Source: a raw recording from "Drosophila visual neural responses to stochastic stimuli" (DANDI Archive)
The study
The authors alter ion channel expression in single cell types of the fruit fly motion-detection circuit and use imaging to ask how the timing of excitatory and inhibitory inputs relates to the speed tuning of the direction-selective T4 (light edge) and T5 (dark edge) cells. Mi1 is an excitatory medulla input to T4.

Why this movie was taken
It is one of many recordings of Mi1 calcium signals in manipulated and control flies, not chosen for what it shows. This is a living female Drosophila with RNAi against the potassium channel slowpoke in Mi1; Mi1 expresses GCaMP6f (brighter when calcium rises). Two-photon imaging of the optic lobe, 930 nm excitation, one fluorescence panel. The session used visual stimuli, but what was shown during this clip, and when, is not stored. The clip is an excerpt of 59.69 s (195 frames), each averaging 4 raw frames, about 0.31 s per frame at the stated 13 Hz (a series header says 3 Hz, taken to be an error), so faster changes are blurred. Frames appear already motion-corrected, which can leave black margins and jumps; lightly smoothed, fixed contrast, enlarged 2x. Stripes or uniform flicker are probably stray stimulus light. Scale and orientation are not recorded.

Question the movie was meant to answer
How does calcium in Mi1 neurons with slowpoke RNAi vary over time during a visual stimulus session, and where in the field?

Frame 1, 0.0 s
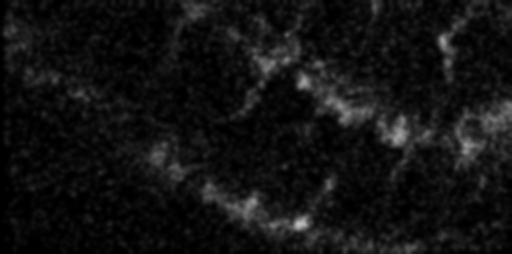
Mi1 neurons repeat across the medulla, roughly one per column, each viewing one small patch of visual space. A Mi1 axon runs down its column and branches in layers M1, M5 and M9/10. Other work shows that photoreceptors signal light to L1, whose glutamate inhibits Mi1. When light increases, L1 releases less, so Mi1 depolarises, calcium enters, and the cell releases acetylcholine onto T4 dendrites in M10. L1 is not the whole story: removing the glutamate receptor GluClα from single ON cell types leaves their light responses largely intact, so other inputs, including GABAergic ones, also shape them [PMC6845231]. Slowpoke is a calcium-activated potassium channel that normally helps repolarise cells. Its knockdown may therefore enlarge or prolong Mi1 responses and shift the timing of T4's excitation, although compensation by other channels could hide this.

Here the Mi1 arbors form two roughly parallel, beaded bands, probably two of the medulla layers, with thin neurites, probably axon segments, leaving them toward the space between. Which layers they are cannot be settled without orientation. GCaMP6f is brightest in separate clumps, likely the terminals of single columns or small groups, and dim in the connecting neurites, where there is less membrane and cytoplasm in the optical section. One frame cannot separate resting calcium from uneven expression or focus, so this is only a reference. Columns driven by light should brighten relative to it, and in several layers if the whole cell responds.

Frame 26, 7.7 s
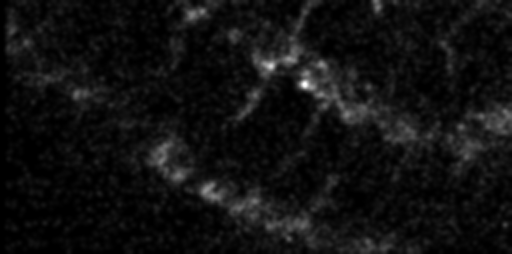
Neighbouring Mi1 columns fire calcium transients one after another. Following a rise shared by all of them at 0.9 s, the farther upper-band clump and the kinked neurite above it are bright between 3.4 and 4.3 s, joined by the adjacent central clump at 4.3 s. As these fall, the Y-shaped arbor, the neurite descending from it and the hooked lower-band arbor it points toward surge at 4.9 s. They peak near 5.2 s at more than twice their starting GCaMP6f signal and stay high until 5.8 s; after a dip at 6.2 s and a partial rebound, the transient is mostly over by 7.7 s. The arbors keep their shapes as they brighten, which favours calcium over a focus shift. The joint rise in both layers and the neurite suggests depolarisation spreading along whole cells, probably when L1 inhibition lifted as their patch of visual space brightened.

The farther clump and the kinked neurite meanwhile dim together, to about half their starting level by 7.7 s, so the neurite's fading needs no focus change and the two may belong to one column. Different columns therefore seem to be driven at different times, as a patterned or moving stimulus would do. Without a control or stimulus timing, the decay cannot be attributed to slowpoke loss.

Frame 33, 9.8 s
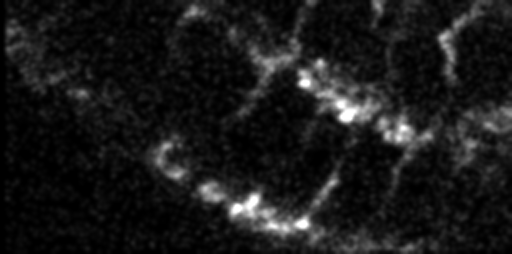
A second calcium transient arises in different Mi1 columns from the first, roughly 4 s later: the central columns and the arbor beside the Y-shaped one, rather than the Y-shaped arbor itself. GCaMP6f stays low until 9.2 s, then about doubles within one frame at 9.5 s in the central upper-band clumps, the lower-band clumps and the axon segment between them. That axon lights up along a line joining the two bands, with calcium rising at both ends, which strengthens the case for whole-cell depolarisation, probably by renewed release from L1 inhibition.

Neighbouring columns are not in step. One lower-band clump already dims by 9.8 s, while the next upper-band clump and its descending neurite are still rising. Those columns had brightened weakly near 8.6 s, together with a kinked neurite above them. The Y-shaped arbor on the other side gains only slightly, its hooked lower-band partner rises briefly, and the outermost arbors stay near their usual level, so a uniform flash or a general focus shift is unlikely. A patterned stimulus would fit; slowpoke's contribution remains untestable here.

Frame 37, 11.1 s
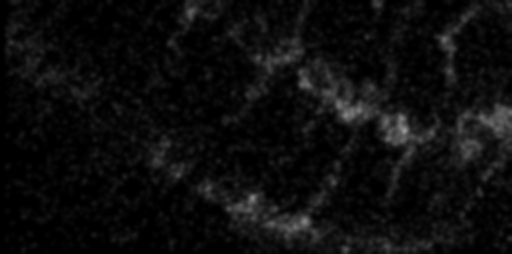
The central Mi1 columns now shed their calcium, and they do so in sequence. GCaMP6f falls first in the hooked lower-band arbor and its neighbour, which are already dim by 10.5 s, and in the upper clump beside the Y-shaped arbor. The central clumps and their axon follow. The bright terminal at the foot of that axon outlasts it, staying high at 10.5 s like the farther clump and the kinked neurite and fading only by 11.1 s, so it may belong to the farther column rather than to the axon above it. The kinked neurite is brightest near 10.2 s. The outermost arbors roughly hold their signal until 10.5 s, while a faint neurite descending from them appears.

This order suggests that drive passed from column to column across the retinotopic map, as a moving edge or changing pattern would produce, with L1 inhibition probably returning to the earlier columns first. By 11.1 s every column is low. The axon and the central clumps at its two ends fade together over about a second. That reflects calcium clearance and closing channels, but GCaMP6f's own slow decay probably stretches it, so a prolonged tail from slowpoke loss cannot be read here.

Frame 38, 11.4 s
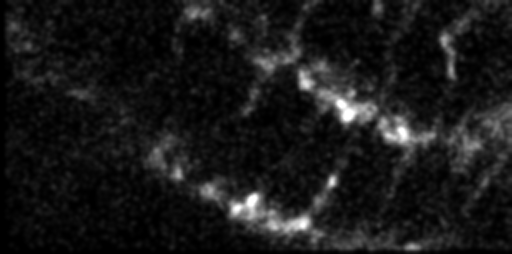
Mi1 calcium rebounds within a single frame across nearly the whole field, only a frame after the second transient had faded. GCaMP6f more than doubles in the central clumps, the farther clump, the kinked neurite and the lower-band clumps, and in the Y-shaped and hooked arbors from a dimmer start. The lower part of the central axon brightens most, with one varicosity standing out. The outermost arbors gain least and change outline slightly. A joint rise in both layers and the axons between them fits whole-cell depolarisation in many columns, probably from another release of L1 inhibition over a large patch of visual space.

Other explanations fit less well. Most arbors keep their shapes and positions as they brighten, so tissue movement is not needed, although a small focus change could contribute at the outermost arbors. In a control fly recorded over the same stretch of its session, Mi1 signal also rises at this moment, and stray screen light outside the tissue fluctuates in step in the two recordings, so both flies were probably shown the same sequence. That makes visual drive the likelier cause. The rise has not yet decayed, so it says nothing about slowpoke.

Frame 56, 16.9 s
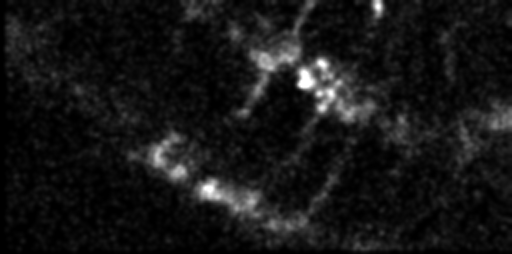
Mi1 activity has moved to a neighbouring set of columns. The columns that were active at 11.4 s dip and recover by 13.2 s, then lose GCaMP6f signal over about 3 s in both layers, as do the kinked neurite and the next upper-band column. The upper arbor beside the Y-shaped one is brightening again by 16.0 s and is brightly beaded by 16.9 s. Its own descending axon appears, and the lower clumps it points toward brighten along with the hooked arbor, while the Y-shaped arbor gains modestly.

This matching shift in both layers suggests that whole cells viewing adjacent patches of visual space were released from L1 inhibition as earlier ones lost drive. It runs opposite to the sequence I proposed at 11.1 s, so a single steadily moving edge is less likely than a changing pattern. Because some columns gain in both layers while their neighbours lose in both, a general focus shift is unlikely. The fade of the earlier columns is uneven, with brief rebounds, so it probably follows declining drive, and slow decay cannot be assigned to slowpoke loss.

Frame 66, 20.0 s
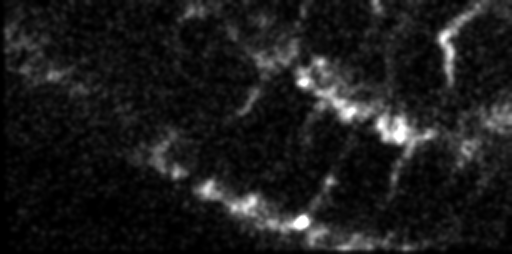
The farther Mi1 column joins in with a strong calcium transient while the arbor beside the Y-shaped one stays active, so activity spreads rather than being handed over. The first arbor dips by about a third by 17.8 s, returns to nearly its peak at 18.5 s and is still bright at 20.0 s, together with its descending neurite and the lower clumps it points toward. The farther upper-band clump and its descending neurite stay dim at 18.5 s, so that recovery belongs to one column and is not a focus change. They strengthen slowly from about 19.1 s, then surge between 19.4 and 20.0 s. The kinked neurite rises with them. So does the terminal at the foot of the central axon, more steeply than the axon itself, which again places that terminal with the farther column. The Y-shaped and hooked arbors change little.

The kinked neurite was already faintly visible and brightens along the same path, so calcium entry explains this better than a focus shift. It also rose with this column near 8.6 s, so it is probably part of the same cell. L1 inhibition probably lifts from a second patch of visual space before it returns to the first. The transient has not yet visibly decayed, so its duration is still open.

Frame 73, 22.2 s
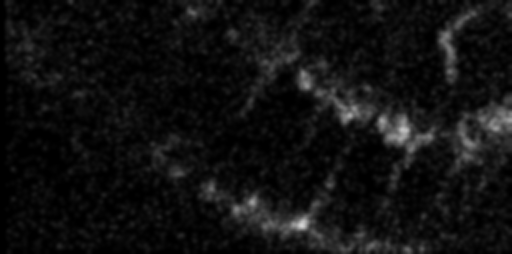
The strongly driven Mi1 columns peak by about 20.3 s and then lose much of their calcium signal within a single frame, while the farther column and its outermost neighbours hold more of theirs. Between 20.3 and 20.6 s GCaMP6f falls by roughly 40% in the farther clump, the central clumps and the arbor beside the Y-shaped one, and by about half in the Y-shaped and hooked arbors. The outermost arbors also peak at 20.3 s but fall by only about a sixth, staying above their 20.0 s level. Returning L1 inhibition in many columns, weakest at this end of the field, could explain this.

The arbors keep their outlines as they dim, so the frames give no direct sign of a focus shift, though a small one along the optical axis cannot be excluded.

The fall is not followed by a smooth decay. The central, Y-shaped and hooked arbors stay low, whereas the farther clump, the kinked neurite and the terminal they share recover together at 21.2 s before weakening at 22.2 s. This plateau in one cell is probably renewed drive. Much of the signal can drop in 0.3 s, so this fall shows no slowpoke-dependent tail.

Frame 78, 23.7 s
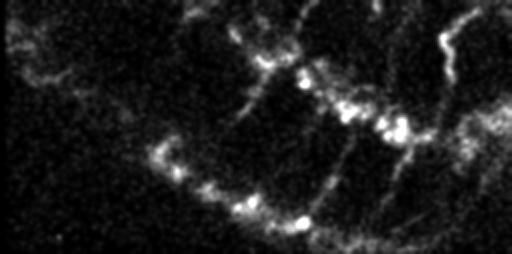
Mi1 columns across the field now gain calcium nearly together, the broadest activation so far. Until 23.1 s the central, Y-shaped and hooked arbors only flicker at a low level, while the farther clump and its kinked neurite remain moderately bright. GCaMP6f then climbs over two frames in the central upper-band clumps, their lower-band counterparts, the axon segment between them and the kinked neurite. The Y-shaped and hooked arbors, with their descending neurite, rise through both frames and most steeply between 23.4 and 23.7 s.

Because both layers and the axons between them brighten, whole cells are probably depolarising, perhaps as a large area of visual space brightens and L1 inhibition lifts in many columns. In a control fly recorded over the same stretch of its session, Mi1 brightens at the same moment, which fits a shared visual stimulus. The outermost upper-band arbors rise only modestly and the tissue-free background stays dark, which argues against stray stimulus light as the source. Fine neurites and faint distant arbors also sharpen, as expected if they carry more calcium, though better focus could add to it. The rise has not visibly ended, so it says nothing yet about slowpoke-dependent decay.

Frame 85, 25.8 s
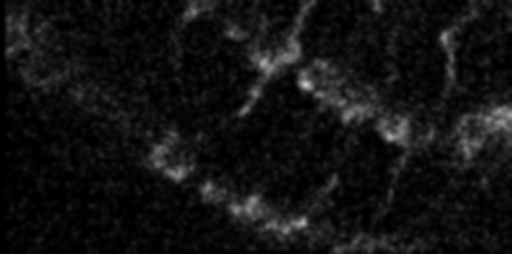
The broad Mi1 activation now subsides over about 2 s, the most graded decline so far, after reaching one more group of columns. As the central clumps begin to dim, the outermost upper-band arbors surge at 24.3 s. Faint neurites descend from them, and the lower band beneath also brightens, so these cells probably depolarised about half a second late, as a spreading or changing pattern would produce.

The farther clump and kinked neurite stay bright through 24.3 s and are clearly weaker by 25.2 s. At 24.6 s a side branch links that clump's descending neurite toward the kinked one, strengthening the case that they form one axon.

Returning L1 inhibition probably closes calcium channels while pumps clear calcium. The hooked and Y-shaped arbors partly recover at 25.5 s, through brief drive or focus. The roughly 2 s decline may combine fading drive, clearance and GCaMP6f kinetics, so slowpoke's share remains unknown without a control.

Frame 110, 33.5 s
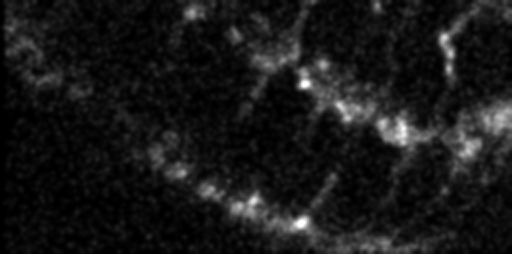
Mi1 activity alternates between two groups of columns, and each group keeps its own membership. At 27.1 s calcium is high in the Y-shaped arbor, its descending neurite and the hooked lower-band arbor, while the farther clump and kinked neurite are nearly dark. By 31.1 s this has reversed: GCaMP6f is high in the central and farther clumps, kinked neurite, lower terminals and their axon segment, and the first group is at its weakest. L1 inhibition probably lifts from neighbouring patches of visual space at different times. Uneven focus change could contribute, but the repeated pairing across layers favours whole-cell drive.

At 32.3 s a faint process continues from the kinked neurite toward the farther clump's side branch, further evidence for one axon. Both remain bright at 33.5 s as the central clump fades and the outermost arbors and their neurites strengthen. This sustained signal could reflect continued or repeated drive as well as slow repolarisation, so it does not isolate slowpoke's effect.

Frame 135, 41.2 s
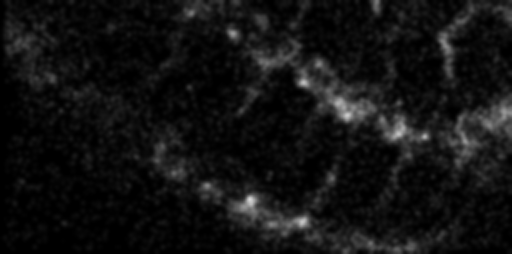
Mi1 activity swings across to the Y-shaped and hooked arbors and then partly back, the same alternation between neighbouring columns as before. The farther clump and kinked neurite stay bright through 34.8 s, weaken by 36.0 s and nearly go dark at 37.5 s. Meanwhile GCaMP6f rises in the Y-shaped arbor, its descending neurite and the hooked arbor, strongest near 37.8 s, when most columns brighten for a single frame. They fade by 40.0 s as the farther clump recovers. All columns then dip at 40.6 s and the central and farther ones recover within a frame. L1 inhibition probably lifts from the two patches of visual space in turn. A slow tilt of the tissue could produce a similar seesaw, but the central clumps between them rise and fall on their own schedule, which favours separate drive.

At 34.8 s the kinked neurite nearly joins the farther clump's side branch, the best support yet for one axon. At 40.0 s the lower terminal is bright with the farther clump while the central axon segment above it is dim, further evidence that this terminal belongs to the farther column. The farther clump's loss over 2 to 3 s is too open to changing drive to reveal slowpoke's role.

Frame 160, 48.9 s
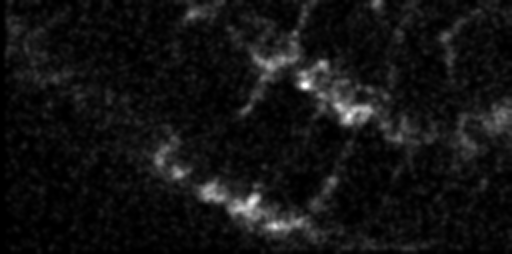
Mi1 columns fire two separate calcium transients about a second apart, the second reaching more columns than the first. After a brief rise at 41.8 s, the outermost arbors hold their signal at 42.5 s while most others dim. At 43.7 s GCaMP6f is high in the central and farther clumps, the kinked neurite and the lower terminals, but the Y-shaped and hooked arbors stay near their usual level. Every column then falls, and the Y-shaped and hooked arbors are at their dimmest at 44.3 s. At 44.9 s nearly all columns jump within one frame, the Y-shaped and hooked arbors most of all. A control fly recorded over the same stretch of its session shows the same rise, trough and second rise, so two releases from L1 inhibition driven by the stimulus, over different areas of visual space, probably explain this better than a lag within one event.

At 43.7 s the axon segment is continuous from a central clump to the lower band, where the central column's own clumps brighten with it.

Most of the signal is lost by 46.5 s. The Y-shaped, hooked and central columns then recover through 48.9 s, while the farther clump and kinked neurite stay weak, so the groups separate again through selective drive. The central clumps lose half their signal within 0.6 s after 43.7 s, with no obvious long tail, although one fly cannot resolve slowpoke's effect.

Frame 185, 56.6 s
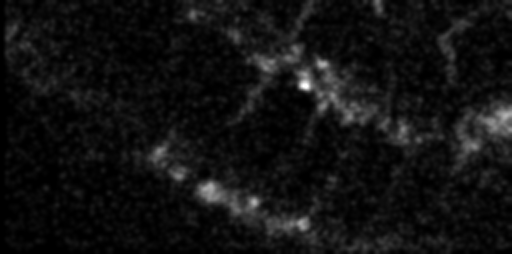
Mi1 drive returns to the farther column and then leaves it for the columns on either side. From 49.8 s GCaMP6f rises in the farther clump, its descending neurite, the kinked neurite and the lower-band terminal that brightens with them, while the Y-shaped and hooked arbors dim. The central clumps and their axon are active as well. The farther clump peaks near 51.1 s. All columns dim together by 52.3 s, the farther and outermost ones least. Drive then returns in short bursts, at 53.2 to 53.5 s and again at 54.2 to 54.5 s, when the central clumps rebound more than the farther one.

By 55.4 s the farther clump and kinked neurite are nearly dark together, as expected of one cell, while the Y-shaped, hooked and outermost arbors are bright. A dark column between brighter ones is hard to explain by the simple tissue tilt I raised at 41.2 s, so column-specific release from L1 inhibition is more likely, though uneven focus remains possible. By 56.6 s the Y-shaped and hooked arbors are dim.

The farther column's strongest signal lasts about 2 s, which could be repeated drive or slow repolarisation, so slowpoke's role remains unresolved.

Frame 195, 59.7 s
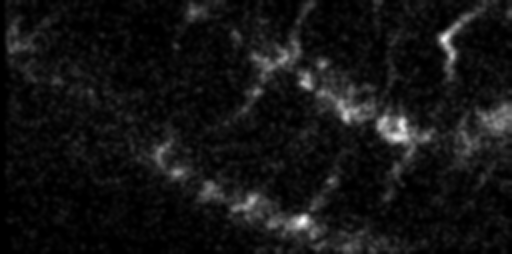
Mi1 activity ends the clip with another broad transient, then a handover to the farther column. The fade in the Y-shaped and hooked arbors at 56.6 s was only a brief dip: both recover together by 57.2 s, while the farther clump and kinked neurite stay weak. At 58.8 s GCaMP6f jumps in nearly all central columns and both layers, most strongly in the Y-shaped and hooked arbors, but the outermost arbors have dimmed, so the rise is not uniform.

The Y-shaped and hooked arbors then fall together from 59.1 s, as expected of one cell. The farther clump, its descending neurite, the kinked neurite and their lower-band terminal keep rising to a peak at 59.4 s and only begin to fall in the last frame, again behaving as one cell. L1 inhibition probably returns to one patch of visual space while staying lifted a little longer from the next.

At 57.5 s the central axon segment is visible while the lower terminal is dim, like the farther clump, so the two belong to different columns. The clip supports column-specific, fluctuating Mi1 calcium, but cannot isolate slowpoke's effect.

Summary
Mi1 neurons repeat column by column across the medulla, carrying a light-increase signal through several layers to T4. Other work shows that brightening relieves L1's glutamatergic inhibition, so Mi1 depolarises and calcium enters, although other inputs also support the light response [PMC6845231]. Here GCaMP6f rose and fell repeatedly in five neighbouring columns. In each, the upper arbor, its axon where visible, and one stretch of the lower band fluctuated together (correlation 0.90 to 0.96 between upper and lower arbors in four columns, 0.79 in the outermost), whereas adjacent columns shared less (0.3 to 0.6) and most distant ones almost nothing. The Y-shaped and hooked arbors led near 5.2 s, the central column at 9.5 and 11.4 s, the arbor beside the Y-shaped one from 16.6 to 20.3 s, and the farther column at 20.0 s. Broad transients came at 23.4–24.3, 44.9 and 54.5 s. Between them the Y-shaped and hooked arbors often alternated with the farther column (27.1 versus 31.1 s; 37.5 s; 50.2–55.4 s), which last peaked at 59.4 s. Changing visual drive to neighbouring columns probably explains this; focus shifts contributed little, since arbors kept their shapes and positions. Slowpoke loss could prolong calcium signals, yet falls of about 40% within 0.3 s occurred and no consistent slow tail emerged.

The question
The movie answers this partly. It shows where and when Mi1 calcium varies: in transients and plateaus lasting about 0.3 s to several seconds, irregularly spaced, column by column and through both bands. The clearest frames are 9.2–9.8 s (fast central rise), 19.4–20.3 s (farther column), 23.1–24.3 s (broad rise with a late outer group), 43.7–44.9 s (two transients a second apart) and 27.1 versus 31.1 s (alternation). At 55.4 s a dark column lies between bright ones, which argues against tissue tilt.

Part of the variation is probably stimulus-driven. In a control fly recorded over the same stretch of its session, screen light outside the tissue fluctuates in step with that seen here (correlation about 0.7, no delay), so the sequence was probably the same. That fly's Mi1 signal tracks the farther (0.66), central (0.58) and outermost (0.47) columns here, but not the Y-shaped arbor or the one beside it. All five columns also tend to brighten about 0.3 s after the screen light does, weakly but with the sign expected of ON cells. The stimulus itself, exact kinetics and slowpoke's effect remain unknown: frames are averaged, and one fly per genotype viewing different columns cannot be compared.

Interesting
1. The farther clump, its descending neurite, the kinked neurite and the bright lower terminal rise and fall together, and a side branch nearly joins clump and kinked neurite at 34.8 s. They are probably one Mi1 cell (confident). The central axon that seems to end at that terminal instead follows the central clumps, which is why the two part company at 40.0 and 57.5 s. Sparse labelling or a z-stack would confirm this.

2. Neighbouring columns follow different schedules under what was probably a shared stimulus, and only some match the control fly. They may view different patches of the screen, or the Y-shaped column may be off its patterned area (moderate confidence). Receptive-field mapping would decide.

3. The outermost arbors peaked about half a second after the central columns at 24.3 s, and over the clip they tend to trail the farther column. Drive may sweep across the retinotopic map, or columns may differ in delay (low confidence in the cause). Flashes and edges moving in opposite directions, imaged faster in knockdown and control flies, would separate these.

